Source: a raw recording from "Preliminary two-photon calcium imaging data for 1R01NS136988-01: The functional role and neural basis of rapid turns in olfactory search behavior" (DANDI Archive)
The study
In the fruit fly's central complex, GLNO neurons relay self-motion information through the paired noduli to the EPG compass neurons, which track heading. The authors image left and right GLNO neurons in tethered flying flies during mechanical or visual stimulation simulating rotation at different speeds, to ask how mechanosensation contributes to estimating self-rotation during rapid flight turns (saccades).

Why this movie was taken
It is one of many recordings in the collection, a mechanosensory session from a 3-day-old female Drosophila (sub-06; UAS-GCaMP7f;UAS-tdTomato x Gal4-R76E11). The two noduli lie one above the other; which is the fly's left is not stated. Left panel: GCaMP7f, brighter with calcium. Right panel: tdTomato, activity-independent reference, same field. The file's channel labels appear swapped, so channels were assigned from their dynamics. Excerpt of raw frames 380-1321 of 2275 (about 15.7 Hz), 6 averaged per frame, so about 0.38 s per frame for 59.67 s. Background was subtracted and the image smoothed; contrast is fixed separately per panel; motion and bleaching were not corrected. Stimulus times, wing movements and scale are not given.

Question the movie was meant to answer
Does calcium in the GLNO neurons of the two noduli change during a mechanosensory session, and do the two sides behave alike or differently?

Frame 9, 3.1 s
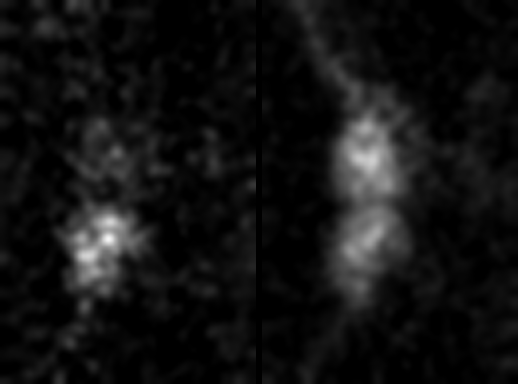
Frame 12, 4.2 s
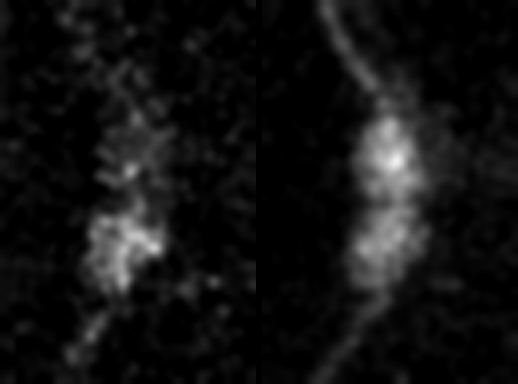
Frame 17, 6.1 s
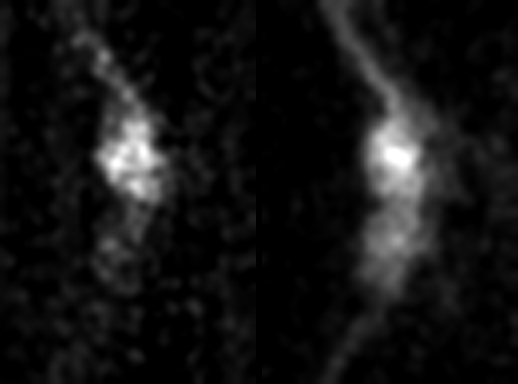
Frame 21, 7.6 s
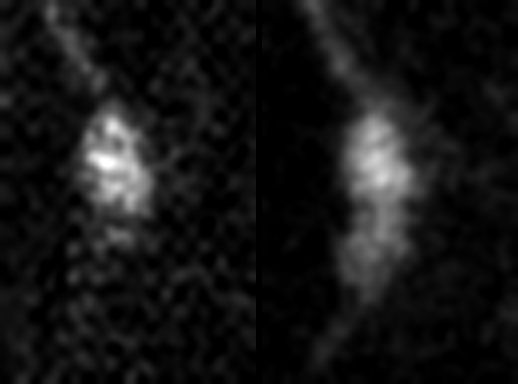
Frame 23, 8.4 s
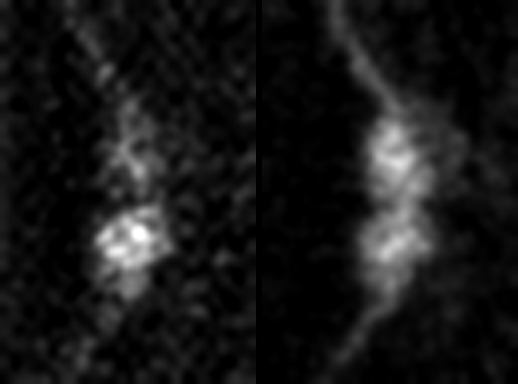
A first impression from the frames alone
Large brain shifts run across the left-right axis, yet accompany a one-sided GLNO burst. Seen: at 3.1, 7.6, 17.2, 36.3 and 44.8 s both noduli jump together in the same direction, roughly perpendicular to the line joining them; the notes add a sixth shift at 40.9 s. Each meets a strong lower-nodulus burst with or within about a second of it. Known: the paired noduli lie on either side of the midline, so that line is the fly's left-right axis. Inference: the tissue moves along a midline-symmetric axis, as a proboscis, leg, abdomen or flight start/stop movement might produce, and not sideways as a yaw torque might. A symmetric-looking movement paired with activation of one side is unexplained. It could mark a stimulus, a motor event with a lateralised component, or a corollary signal. Five lower bursts (12.6, 22.2, 31.0, 50.5, 55.1 s) lack a large shift, so movement is not required.

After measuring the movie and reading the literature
Brain jolts accompany turn-cell bursts on one side
In one minute of one flying fly, the imaged brain region jerked six times in the same direction, roughly square to the left-right line, and each time the self-motion neurons of the same one side burst during the jerk or within about a second; the cause is untested, and the other four flies examined, whose brains stayed nearly still, cannot test the link.

What cannot be tested comes first. There is no stimulus log, wing record or fly video, and no other opened movie contains a comparable jolt, so cause is open and this is a one-fly, six-event, post hoc result.

GLNO neurons feed each nodulus with self-motion signals for the compass. In this fly the two noduli take turns, and the question was whether abrupt brain movements accompany one side.

The movements are real. Activity-independent tdTomato gives six jumps of 4-7 native pixels, six of six in one direction, back within 0.4-1.1 s of the peak. Both noduli move. The motion is nearly perpendicular to the line joining them (6 versus 93 degrees), hence mostly in the midline plane, given that the noduli are paired across the midline. Small rotations of inconsistent sign and dimming of red show it is not a pure slide.

Lower bursts peak within four frames in six of six shifts, upper bursts in one of six. Lower GCaMP 0.8-1.1 s later averages 132 against 72 at random times and 71 at sham times matched for the preceding state of both noduli (p<0.001). But correcting the circular-shift test for every lag and both sides leaves p=0.051, and adding the weaker 10.3 s shift gives six of seven, p=0.057.

Image movement does not manufacture the burst: it is present once the tissue is back in six of six, red is as expected in five of six (not 44.8 s), and a wide uncorrected box shows the same. Averaging six raw frames limits timing to 0.38 s and blurs the jolts, so order within a frame is unknown; it could not create a burst of three to four frames. The clip is 942 of 2275 raw frames, so excerpting could inflate the pairing.

The first framing needs changing. The upper side is on average falling when shifts come, and five of six shifts sit near an upper-to-lower handover (p=0.03, about 0.07 if one is dropped). Sometimes the lower side rises during the shift, and at 17.2 s it was up before. Eight of fourteen lower bursts have no large shift, bursts with shifts are not clearly larger, and small shifts carry no relation.

Five of five other movies (four flies) show opposed alternation with brains moving at most 1.5 pixels.

Likeliest, by inference, is a stereotyped movement or a jolt coinciding with some switches to the lower side. Proboscis, leg, abdomen and flight stop are guesses. Excluding yaw from brain direction is weak, since a fixed head need not move sideways.

Flip-flopping noduli are known for P-EN neurons in walking flies (PMC5440168). Only the displacement pairing is new here.

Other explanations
1) Chance coincidence within the lower side's roughly 5 s rhythm: about 0.2. For: post hoc, n=6, corrected circular p=0.051, handover leave-one-outs 0.066-0.074. Against: state-matched shams p<0.001, burst-level leave-one-outs all p<0.001 against random placement.
2) Motion or focus artefact makes the lower burst: about 0.05. For: both red ROIs dim at shifts; no z information. Against: the burst is there after the tissue is back (6 of 6), lower red as expected for that green level in 5 of 6 (44.8 s is -16.9), similar bursts without shifts, uncorrected wide box agrees.
3) The mechanosensory stimulus itself moves the preparation and drives one side: about 0.25; a version of the best explanation, so it overlaps its 0.5. For: mechanosensory session. Against: no large shifts in the two other mechanosensory flies; intervals irregular (4.6, 9.6, 19.1, 5.0, 3.4 s). Needs stimulus times.
4) The reader's lateralised motor or corollary signal: cannot be separated from 3 here.
5) Green leaking into red (r 0.91 and 0.82, slope about 0.2) biasing registration: too small for a 4-7 px dx shift.

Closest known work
Nearest, PMC5440168 (opened at passages): P-EN calcium in left and right noduli flip-flops with turn direction in walking flies. Same: paired noduli, opposed activity. Different: P-EN not GLNO, walking not flight, no brain displacement in the passages read. What is left as new is only the pairing of a brain displacement with one side, in one fly.
PMC9477501 (opened at passages): connectome; GLNO gives input to PEN neurons. Anatomy only.
PMC6283239 (opened at passage): R76E11 labels a gall/LAL-to-nodulus-1 neuron. Anatomy only.
PMC7316511, PMC5315463 (not opened): proboscis motor control; a lead only.
No open paper pairing brain displacement with one-sided noduli activity appeared in 10 searches; absence from these searches is weak evidence.

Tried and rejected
Graded coupling: among frames with |dx|<1.5 px, dx does not predict the lower/upper ratio at 0-1.5 s (|r| at most 0.06). In the other movies dy correlates with the ratio at lag 0 (up to 0.80), sub-pixel and most likely registration bias from green leaking into red; not used. Consistent rotation: sign varies. Whole-field GCaMP registration fails at 3.1 and 41.3 s in y (returns the search limit, +14), so tdTomato was used. An upper GCaMP rise at 7.6, 17.2 and 36.3 s is not above chance across the six (Gu/Ru p=0.41). Larger bursts at handovers with a shift: ranges overlap. Could not be run: raw 15.7 Hz timing, the other 1333 of 2275 frames, stimulus and wing alignment.

